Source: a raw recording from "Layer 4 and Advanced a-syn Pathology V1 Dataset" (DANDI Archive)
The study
Alpha-synuclein preformed fibrils, which seed Lewy-like aggregates, were injected into mouse primary visual cortex (V1), and neuronal calcium was imaged there in vivo. Scnn1a-Cre:GCaMP8s mice were used for layer 4 (3-6 months after injection) and Thy1-jRGECO1a mice for advanced pathology (11-13 months).

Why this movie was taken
It is one of many runs collected to follow V1 activity; nobody chose it for what it shows. It is a spontaneous activity run from live Thy1-jRGECO1a mouse 1163, 11 months after injection; whether it received fibrils or was a control is not stated. Two-photon imaging of jRGECO1a, a red calcium indicator in excitatory neurons that brightens when they fire and does not label aggregates. Left: fluorescence, fixed contrast. Right: same field, dF/F above each pixel's 30th percentile in this clip, 0% (black) to +60% (white); fine speckle is noise, embossed edges are tissue motion. The clip is 150 frames, 0-59.6 s, 0.4 s apart, from raw frames 621-1220 of 3000 (10 Hz), four averaged per frame, rigidly aligned, smoothed in time and space. Brief events are blurred. Spatial scale and imaging depth are not given; orientation may be rotated or mirrored. No stimulus times are given.

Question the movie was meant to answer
Does fluorescence change in this field during a spontaneous run, and if so where, when and for how long?

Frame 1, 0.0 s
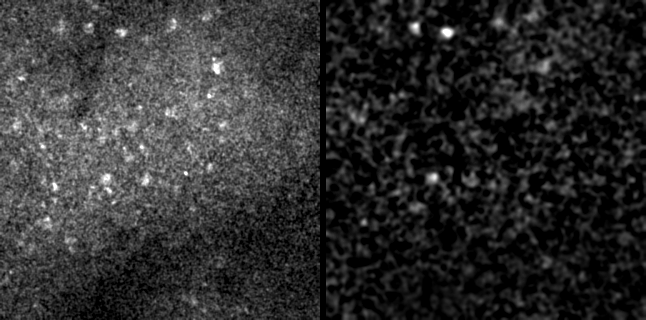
These are excitatory neurons of mouse visual cortex, expressing jRGECO1a under the Thy1 promoter. When such a neuron spikes, voltage-gated channels admit calcium, the indicator binds it and brightens, and the signal fades over hundreds of milliseconds or more as pumps and buffers clear the calcium. Without a stimulus, firing reflects recurrent cortical input and the animal's internal state. Alpha-synuclein aggregates can disturb synapses and excitability, but this mouse's treatment is unknown and the aggregates are unlabelled, so the run probes activity, not pathology directly.

At the start, somatic activity is sparse. Two neighbouring cell-sized spots near the field edge, and a third well apart from them, stand clearly above their own baselines, so these are probably somata that have just fired or are firing. Most other bright spots show little or no dF/F, including a very compact one that stays dark; resting brightness therefore does not mean activity. Some compact spots may be indicator trapped in lysosomes, as shown for jRGECO1a in mouse V1 (PMC4846379). Diffuse fluorescence between the cells probably comes from dendrites and axons, and it sits about 3% above its baseline throughout the field, so the neuropil is modestly raised. The dim zones may lie beneath vessels or hold less indicator. One frame cannot show whether the three cells fired together or how long their signals last.

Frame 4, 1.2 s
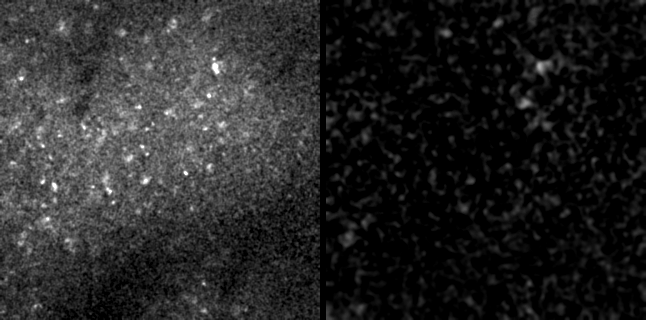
Calcium is being cleared from the neurons that were active at the start while a different neuron takes its turn, so firing passes among a few cells instead of engaging the whole network. The isolated third cell has lost about half its signal by 0.4 s and is near baseline by 0.8 s. Of the neighbouring pair, one decays almost as fast, but the other stays high through 0.4 s, falls from 0.8 s and still keeps a weak signal at 1.2 s. These unequal decays probably reflect spike bursts of different timing or length, with calcium pumped out and the indicator releasing it afterward.

A resting-bright soma across the field, already raised at 0.0 s, peaks at 0.4-0.8 s and is falling by 1.2 s. It adjoins compact beads that are bright at rest, so a responsive soma and, probably, trapped indicator lie together. A weaker spot close by rises late, perhaps a second cell.

The neuropil also declines across the field, from about 3% above baseline to nearly 2% below it by 1.2 s. Compact spots do not blur as this happens, so less axonal and dendritic activity is a likelier cause than a focus shift.

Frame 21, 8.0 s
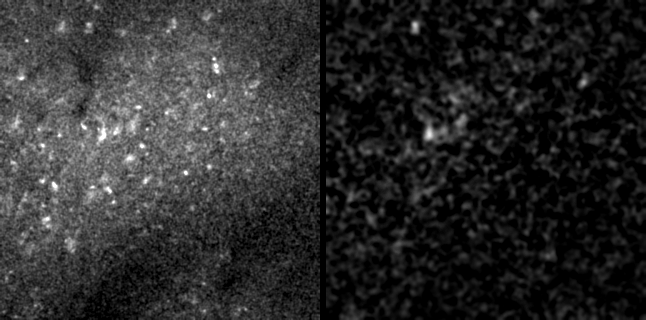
Firing keeps moving between small sets of excitatory neurons, and one set returns. Several separate cells flare at 2.4-2.8 s. A neuron near the field edge then peaks at 3.2 s, and two central cells a short way apart rise together just after it, at 3.6 s. All three are weak by 4.8 s, when the field is almost quiet. Other cells take over: one at the side at 5.6 s, then several separate cells around 6.8 s. The edge cell is strong again by 7.2 s, and the central pair follows at 8.0 s, though one of the pair is weaker. Shared recurrent input, or a common arousal drive, could recruit such a group, but two coincidences do not establish an ensemble, and the edge cell's lead of a few hundred milliseconds means they are not strictly synchronous.

The resting-bright soma of my last note flares again near 2.8 s and then fades, leaving a row of beads. The beads persist while the soma comes and goes, so they probably hold trapped indicator and the soma's rises are real calcium signals. Compact spots keep nearly the same sharpness throughout, which makes focus drift an unlikely source of these transients. Neuropil stays within about 2% of baseline.

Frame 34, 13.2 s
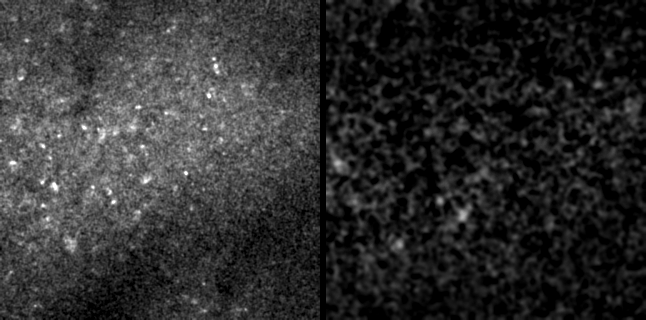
Firing passes to a new set of excitatory neurons, and the earlier trio comes apart. The central pair and their edge partner fade through 8.8 s and are weak by 9.6 s, as calcium is cleared. The pair flicker together weakly near 10.4 s. One of them then rises clearly from 11.6 s to a peak at 12.0 s, while its partner reaches only about half that height, so the group does not always act equally and my ensemble idea weakens.

Near the same edge, separate cells take turns: one at 8.8 s, another at 9.6 s that is still high at 10.4 s, when a third and a distant cell join. They succeed one another along the edge, but hundreds of milliseconds per step is slow for direct synaptic relay. Independent bursts under shared, fluctuating drive are a likelier guess.

Such a drive may be showing in the neuropil, which rises by about 3-4% at 11.6-12.0 s in every part of the field, most around the central cells, and again by about 3% at 13.2 s. Compact spots stay sharp through both rises, so widespread axonal and dendritic activity is likelier than a focus shift. At 13.2 s a few other cells also rise modestly.

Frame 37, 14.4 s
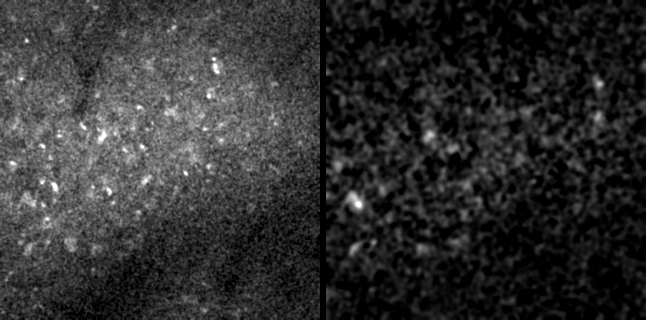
Activity passes from one small set of excitatory neurons to another in little over a second. The modest risers at 13.2 s were the start of larger transients: three well-separated cells are high at 13.6 s. Two are already fading at 14.0 s, while the one at the field edge holds until then and falls by 14.4 s, probably reflecting bursts of different length followed by calcium clearance.

Meanwhile, a neuron just inside that edge climbs from 13.6 s and stays high at 14.4 s, when signal extends into an adjoining spot, either a second cell or more of the same one. One of the recurring central pair brightens more slowly, with a weaker neighbour, and two distant cells also rise modestly. Such staggered onsets suit separate bursts under a shared drive better than one synchronous volley.

The neuropil stays about 2-3% above baseline over most of the field, more in the richly labelled tissue, so widespread input probably accompanies these bursts. Compact spots lose about a tenth of their sharpness at 14.0 s, perhaps a slight focus shift, but too little to explain somatic rises of 30-60%.

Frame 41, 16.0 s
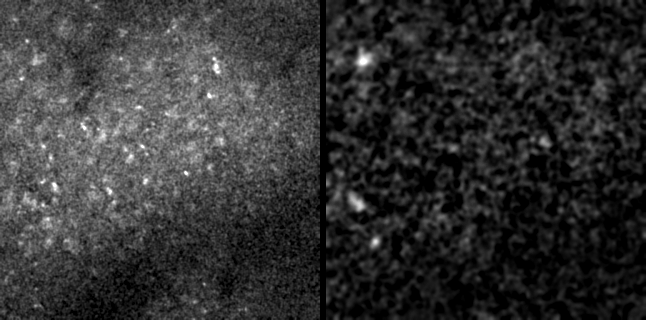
Excitatory neurons keep firing in small, overlapping groups, with calcium signals of very different length. The weaker central neighbour of my last note becomes the stronger: it jumps at 14.8 s, along with a cell farther across the field, and both are high at 15.2 s. The distant one falls first and is near baseline by 16.0 s, while the central one is still strong at 15.6 s and only half cleared at 16.0 s. This shared onset suits bursts of different length under common input, though one coincidence cannot show a connection. The original central cell and the two distant ones meanwhile decline.

The neuron inside the edge stays high through 15.2 s and is only partly cleared at 16.0 s. Its signal has lasted over two seconds, so repeated spiking probably keeps replenishing calcium. A small spot nearby, faint at 14.4 s, strengthens.

By 16.0 s a cell in a previously quiet region brightens abruptly, probably in a burst. In the same step the neuropil rises to about 4% above baseline in every part of the field. Compact spots change sharpness only slightly, so this is more likely a wave of shared axonal and dendritic activity than refocusing.

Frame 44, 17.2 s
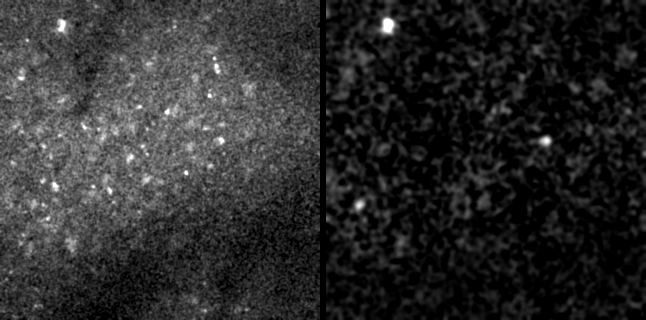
Excitatory neurons continue to fire as scattered individuals while the field-wide input subsides. The cell that appeared abruptly at 16.0 s stays strong at 16.4 s, is lower at 16.8 s and has only a weak signal at 17.2 s. This fast rise and slower fall looks like a burst followed by calcium clearance.

As that cell declines, a neuron beside the vessel-like streak goes from nothing at 16.0 s to one of the brightest in the field at 16.8-17.2 s. It probably fires a strong burst; resting spots barely change sharpness, so refocusing cannot account for it.

A distant cell, modest at 16.0 s, is high by 16.4 s and holds, easing only slightly. Near the edge, the elongated signal shrinks to one compact spot that persists, suggesting two sources with different decays. The small spot nearby is mostly cleared by 16.8 s. Two weak risers come and go. The neuropil falls from about 4% above baseline at 16.0 s to just over 1% at 17.2 s, so somata can keep firing strongly after the shared input has faded.

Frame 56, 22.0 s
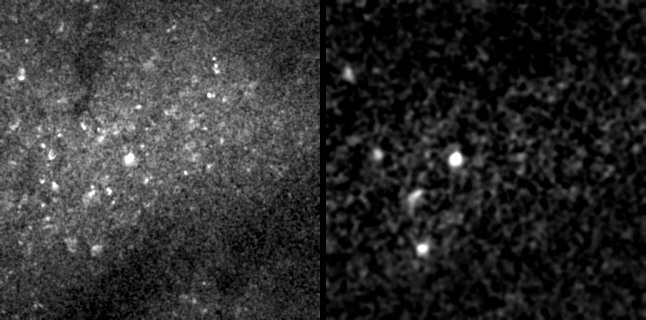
The excitatory network passes through a partial lull and then recruits several neurons almost together. The strong transient beside the vessel-like streak has halved by 18.0 s and is near baseline by 18.8 s, so calcium clears within about a second once spiking presumably stops. The distant cell and the compact spot near the edge also return to baseline, two weaker cells flare at 17.6-18.0 s and fade, and the field is almost quiet by 19.6 s.

One central soma does not join the lull: it jumps at 18.0-18.4 s and then keeps a lower, steady signal until 21.2 s, probably from continued sparse spiking, since nearby resting spots stay sharp. Two neighbouring cells rise together at 20.4 s and weaken unequally; an edge neuron follows at 21.2 s.

The central soma jumps again at 21.6 s and is very strong at 22.0 s, when three other cells have risen and the edge neuron is declining. The shared timing suggests a common excitatory input. Neuropil dF/F climbs from baseline to nearly 3% over the same second and reaches about 7% around the recruited cells, while parts of the field stay flat, so this is a regional recruitment with a matching local input.

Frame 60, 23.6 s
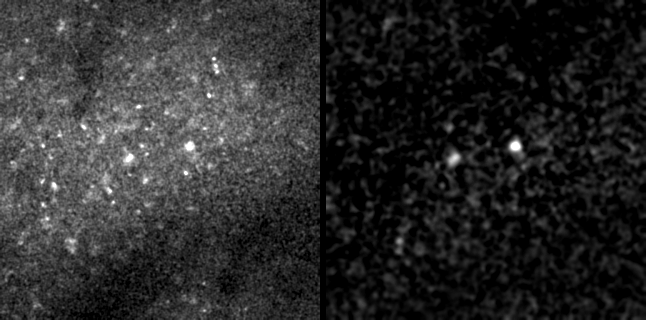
The group recruited at 22.0 s comes apart within about a second, so the common input I proposed was brief or drove its members very unequally. The edge neuron and two weaker members fade by 22.4 s and are near baseline by 22.8 s. The central soma and the strong cell farther from it hold through 22.8 s, then decline, probably because longer bursts kept calcium entering before clearance took over. The strong cell is near baseline by 23.6 s.

A different interior neuron, well away from the central soma, now fires: it is clear at 22.8 s, is the strongest signal by 23.2 s and stays high at 23.6 s. It was inconspicuous at rest, which argues against trapped indicator, and its onset trails the group by about a second, so it probably had its own burst. The central soma dips and partly rebounds by 23.6 s, most simply from renewed spiking, since resting spots keep their sharpness. The neuropil sinks from nearly 3% to about 1% above baseline as the group dissolves.

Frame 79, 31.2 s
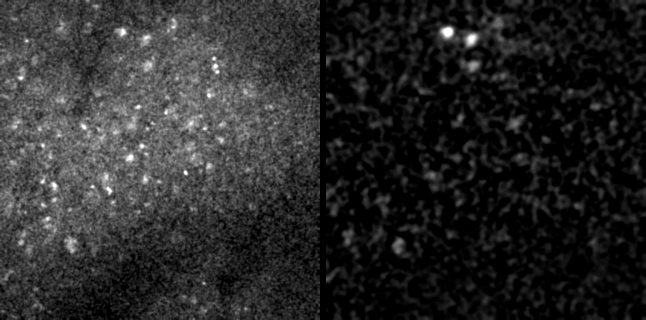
The excitatory neurons now reuse a small central set for several seconds, then activity moves to another group. The strong neuron of 23.6 s weakens, briefly revives near 24.8 s and is faint by 26.0 s, when a separate soma close by has brightened. That neighbour stays high from 26.0 to 30.4 s, the longest strong signal so far, so it probably keeps bursting. It drops to about half by 31.2 s but is not cleared.

The central soma goes its own way: high at 26.0 s, near baseline at 27.2 s, up again at 28.8 s and strongest at 30.0 s, then nearly cleared by 31.2 s. This repeated recovery supports renewed spiking. Its compact spot remains visible once dF/F has gone, so its resting brightness is not ongoing firing.

At 28.8 s several cells toward one edge rise together for about a second, among them the soma bordering the dim zone that was also active at 13.6 s; local shared input is a likely cause. Between 30.4 and 30.8 s two neighbouring cells near another edge switch on almost together, with a weaker third, and stay strong at 31.2 s, probably under shared input. No field-wide rise accompanies them.

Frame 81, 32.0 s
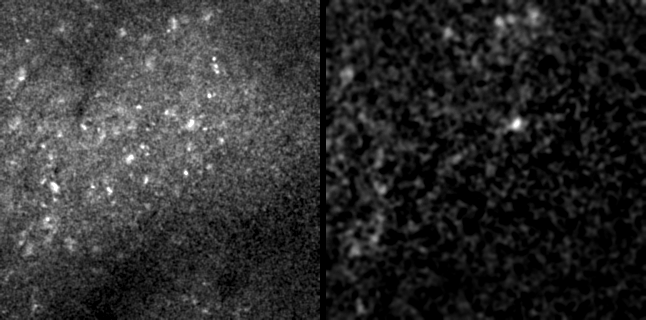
Calcium is being cleared from the neighbouring pair while an interior neuron seen before fires again. The pair decay unequally: one is weaker by 31.6 s and near baseline by 32.0 s, while its partner still keeps a modest signal. Their weaker third companion holds through 31.6 s and then drops, probably because its spiking ended later.

The interior soma is the one that was active from 26.0 to 30.4 s. It had fallen to about half by 31.2 s, then climbs through 31.6 s to become the strongest signal at 32.0 s. Calcium had not been fully cleared before it rose again, so this is probably another burst in a long episode, separate from the edge pair's. A distant edge cell rises at 31.6 s and persists, and two or three spots beyond the pair along their edge brighten modestly.

Weak, patchy dF/F also spreads over one side by 32.0 s, with little change elsewhere. Resting spots keep their sharpness and the field shifts by less than a pixel, so regional axonal and dendritic activity is a likelier source than focus drift.

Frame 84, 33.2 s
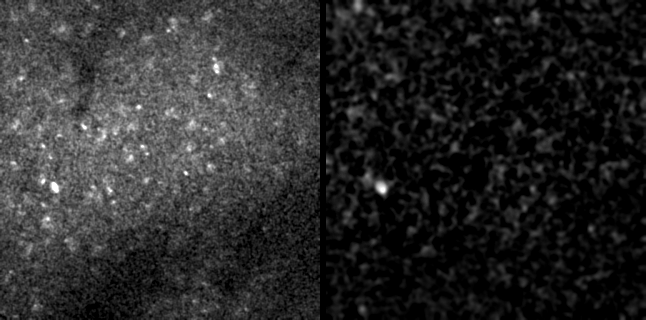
Firing passes to another excitatory neuron while the interior soma of my last note is cleared. That soma holds through 32.4 s, weakens by 32.8 s and is near baseline at 33.2 s, so its long, repeated activity has ended.

A soma across the field, moderately raised at 32.0 s, jumps by 32.4 s, holds through 32.8 s and has eased only slightly by 33.2 s. The fast rise and slow start of decay suggest a strong burst, perhaps with continued spiking. Resting spots lose at most a few per cent of their sharpness over these steps, so this is real calcium entry. A faint signal beside it from 32.8 s could be a neighbour or its own process.

A distant edge cell peaks at 32.4 s and then fades, and the weak risers along the other edge also subside. The neuropil first rises a little further, to about 2.5% overall at 32.4 s and 8% on one side but almost nothing across much of the dim tissue. It is back near baseline by 33.2 s. This is a regional input of about a second, not a field-wide event.

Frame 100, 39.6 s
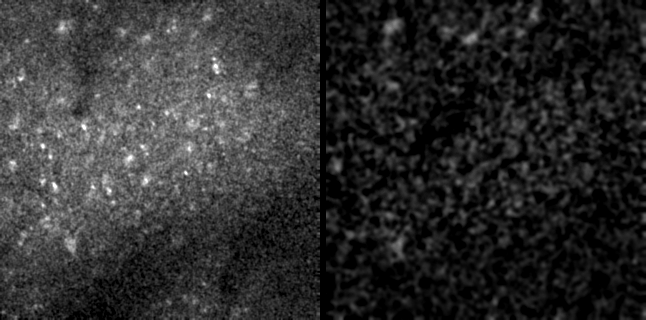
One excitatory neuron now dominates for about four seconds, so it probably bursts repeatedly. The soma that was bright at 33.2 s is near baseline by 34.4 s, when this neuron, bordering the dim zone, has already risen. It peaks near 35.2 s, dips, reaches a second maximum near 37.2 s and is weak after 38.8 s. Two peaks favour renewed spiking over slow calcium clearance alone. The same soma was active at 6.8, 13.6 and 29.2 s, so it is a frequent participant. Two thin processes, probably proximal dendrites, run from it toward the interior and are faintly raised at 34.4-35.2 s, as if sharing the calcium rise. Its length rivals that of the interior neuron at 26-30 s.

Other cells join more briefly. The recurring central soma is weakly raised from 34.0 s, peaks at 36.0 s and is gone by 37.2 s, and small groups near the edges brighten around 38.0-38.4 s, then mostly clear. By 39.6 s a few distant cells are modestly raised, and the neuropil climbs to about 3% above baseline. The tissue moves by less than a pixel and resting spots change sharpness by only about 5%, so this is probably spreading synaptic input to axons and dendrites.

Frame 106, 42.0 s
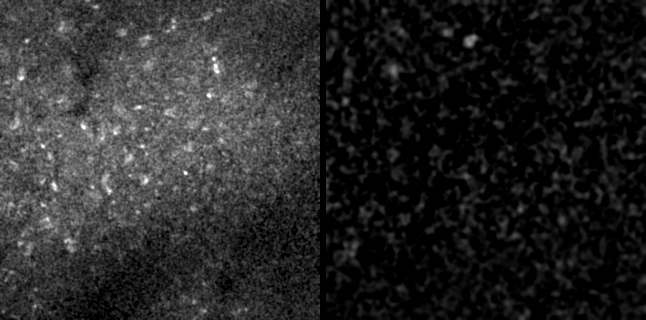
A brief field-wide rise in the neuropil coincides with the recruitment of several excitatory neurons. Diffuse dF/F reaches about 5% at 40.0 s, the largest rise so far. Every part of the field joins, by up to 10% in the richly labelled tissue and 2-3% in the dim zones, and the signal subsides by 40.8 s. Resting spots do not change sharpness with it, and the uneven gain argues against a simple change in illumination, so shared synaptic input to axons and dendrites is the likeliest cause. In other recordings neuropil fluctuations are likewise coherent over at least 200 micrometres of V1 (PMC5519560).

The two neighbours near one edge that fired together at 31.2 s jump by 40.0 s, as do two cells on the vessel-like streak's side. An interior soma, the one strong at 23.6 s, peaks at 40.4 s. It and one of the streak-side cells fade through 40.8 s and are near baseline by 41.2 s, suggesting brief bursts. The other streak-side cell declines more slowly. The edge pair stay high through 41.2 s, probably sustained by repeated spiking after the common input has passed, then weaken unequally until 42.0 s, when the field is nearly quiet.

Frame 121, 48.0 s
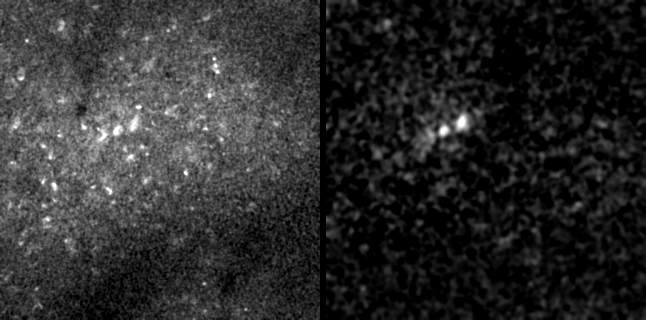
The network first fires through scattered single neurons, then recruits a tight local cluster. A soma bordering the dim zone and weaker spots are raised at 43.2 s. By 44.0 s these give way to a resting-bright soma and an edge neuron. The soma is cleared by 44.8 s, while the edge neuron is still raised. One compact central cell is strong at 45.6-46.0 s and near baseline by 47.2 s, which fits a brief burst; one of the edge pair flares around 46.8 s.

From 47.6 s a central row of three somata rises, and by 48.0 s two are strong with a fainter, diffuse signal at the third. This is not a new group. The outer two are the central pair of 3.6 and 8.0 s, with the middle cell weakly raised each time, and all three were modestly active at 44.4 s. Their repeated joint rises make shared local input, or coupling between neighbours, more likely than at 13.2 s, when I doubted the ensemble.

A small neuropil rise of about 2% at 46.8 s has faded before the row ignites, so it did not simply drive the event. Resting spots stay sharp, so the strong signal is real calcium entry.

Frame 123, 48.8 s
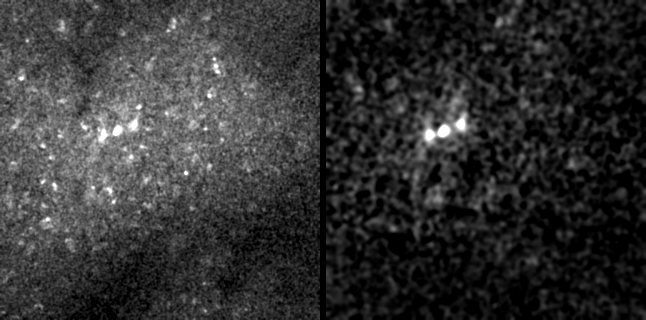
The local cluster completes itself: the third excitatory neuron of the row is now strong, and all three carry strong calcium signals at once. The diffuse signal at the end of the row condenses into a compact soma by 48.4 s and strengthens through 48.8 s. The other two are already close to their plateaus: the middle cell changes little after 48.0 s, and the far one is highest at 48.4-48.8 s. These two began almost together, and only the third trails, by about 0.3 s, so there is no steady march along the row. Bursts building at slightly different rates under shared local input fit better than a synaptic relay. The later third cell also makes three parts of one neuron less likely.

The neuropil rises with them, from about 1% at 48.0 s to more than 3% at 48.8 s. The rise is largest, about 8%, around the row and weakest in the dim tissue, so the somata sit at the centre of a broader input to axons and dendrites. Resting spots change little in sharpness, so a focus shift does not explain it. Beyond the row only weak spots and a small patch near a field edge rise, so strong somatic firing stays local.

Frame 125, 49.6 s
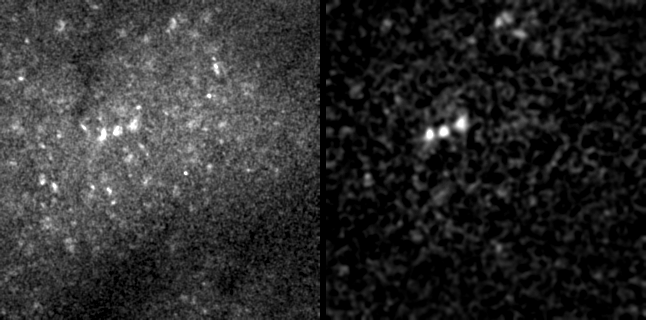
The three neurons in the central row keep firing together, and their calcium signals barely change. All remain strong through 49.6 s, well over a second after the event began, so repeated spiking probably still replenishes calcium in each. The middle cell is the first to weaken, losing about a tenth of its signal by 49.6 s, while its two neighbours stay within a few per cent to a tenth of their peaks. Clearance may just be starting to outpace entry in the middle cell.

The neuropil falls over the same steps, from more than 3% above baseline to about 1.4%, and the weak dF/F around the row goes with it while the somata stay bright. Strong somatic firing therefore outlasts the visible input, perhaps through sustained drive to these cells alone or recurrent excitation between them. The small patch near the far edge brightens by 49.2 s and then holds, and a second spot beside it grows by 49.6 s, probably separate cells becoming active.

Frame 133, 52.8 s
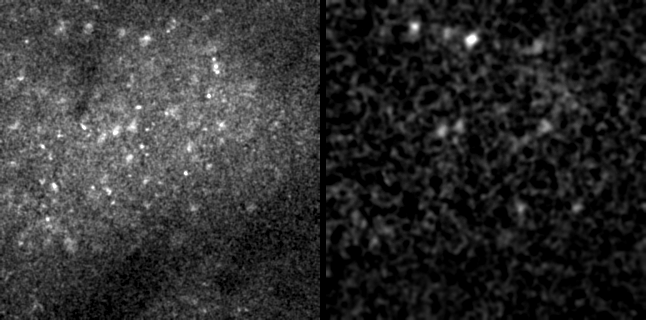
The central trio's joint firing ends, and another excitatory neuron takes over near the field edge. All three cells are still strong at 50.0 s, though the middle one is weakening, and have dropped steeply by 50.8 s. Such a near-common fall suggests that shared drive was withdrawn and calcium clearance took over; resting spots keep their sharpness, so it is not a focus effect. The outer cell then fades toward baseline, while the middle cell and its inward neighbour keep a moderate signal through 52.8 s, probably from sparser spiking.

The edge neuron rises by 50.0 s, before the trio falls, and stays strong through 52.8 s, so it probably spikes repeatedly. Its neighbour is raised more weakly; these are the same two cells that fired together at 31.2 and 40.0 s, so this pair too recurs. The cells that rose along this edge at 49.2-49.6 s part company: one peaks at 50.8 s and then fades, the other declines steadily. At 52.8 s another edge cell, last strong near 7.6 s, brightens abruptly. A few scattered weak rises accompany it as the neuropil climbs to about 2.5% above baseline.

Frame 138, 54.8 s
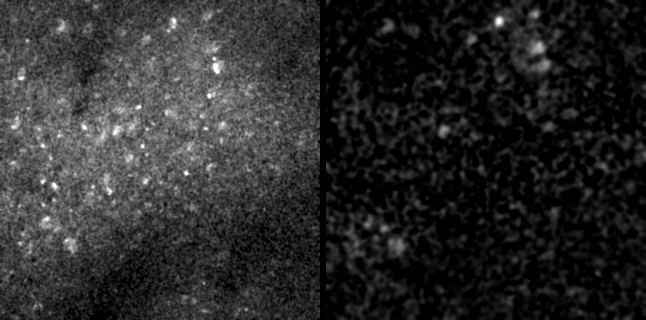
Firing moves along one edge of the field in two steps, each within about a second. The edge neuron that had dominated since 50.0 s is cleared gradually and is weak by 54.0 s, after about three and a half seconds of strong signal. The one that appeared at 52.8 s stays strong through 53.6 s. A neighbour farther along joins it from 53.2 s, and both drop by 54.0 s, probably after short bursts. Two cells bordering the dim zone also flare briefly around 53.2 s. These bursts fall within a modest neuropil rise, about 3% at 53.2 s and present in every part of the field, so shared input probably favours them.

Recruitment then skips to the opposite side of the first edge neuron: two cells rise from 53.6 s and remain active at 54.8 s, and the soma beside the row of beads brightens with them. This reversal argues against a wave travelling along the edge and fits separate bursts under shared, fluctuating drive.

The trio's middle cell strengthens until 53.6 s as its inward neighbour fades, so it is probably spiking on its own. It weakens at 54.4 s and partly returns by 54.8 s. Resting spots stay sharp, so this too is probably a change in spiking.

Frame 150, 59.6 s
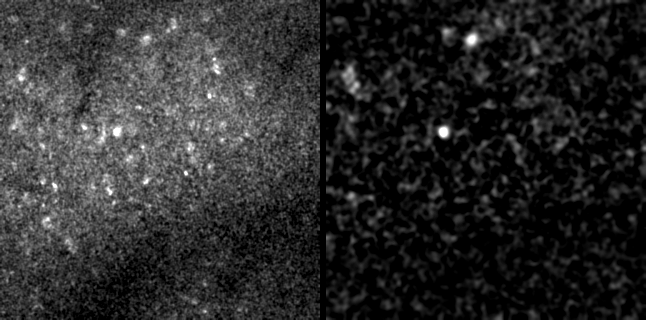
Two well-separated excitatory neurons now fire in repeated, similar bursts. They are the trio's middle cell and the edge soma that dominated at 50-53 s. Both are up at 55.6 s, weaker at 56.4 s, strong together at 57.2 s and strong again at 59.6 s. They do not move in lockstep: the middle cell is already down at 56.0 s, when the edge soma is at its peak, and it recovers first, from 58.8 s, when the edge soma is still low. In this last bout it leads by up to about 0.4 s. Three loose coincidences could come from a shared, fluctuating drive, but the two cells show no clear tie over the whole clip, so chance remains possible. The edge soma's weaker neighbour is a firmer partner, reappearing at both strong peaks as it did at 31.2 and 40.0 s.

Of the two cells on the other side of the edge soma, one is largely cleared by 56.4 s while the other sinks to a lower, lasting signal. Another edge cell flares near 56.4 s, and a distant cell fires at 58.8 s as the edge soma is low, so not everyone follows their rhythm. By the clip's end somatic activity remains sparse, recurring and local, and the neuropil is near baseline; the coarse speckle at 59.6 s is mainly noise.

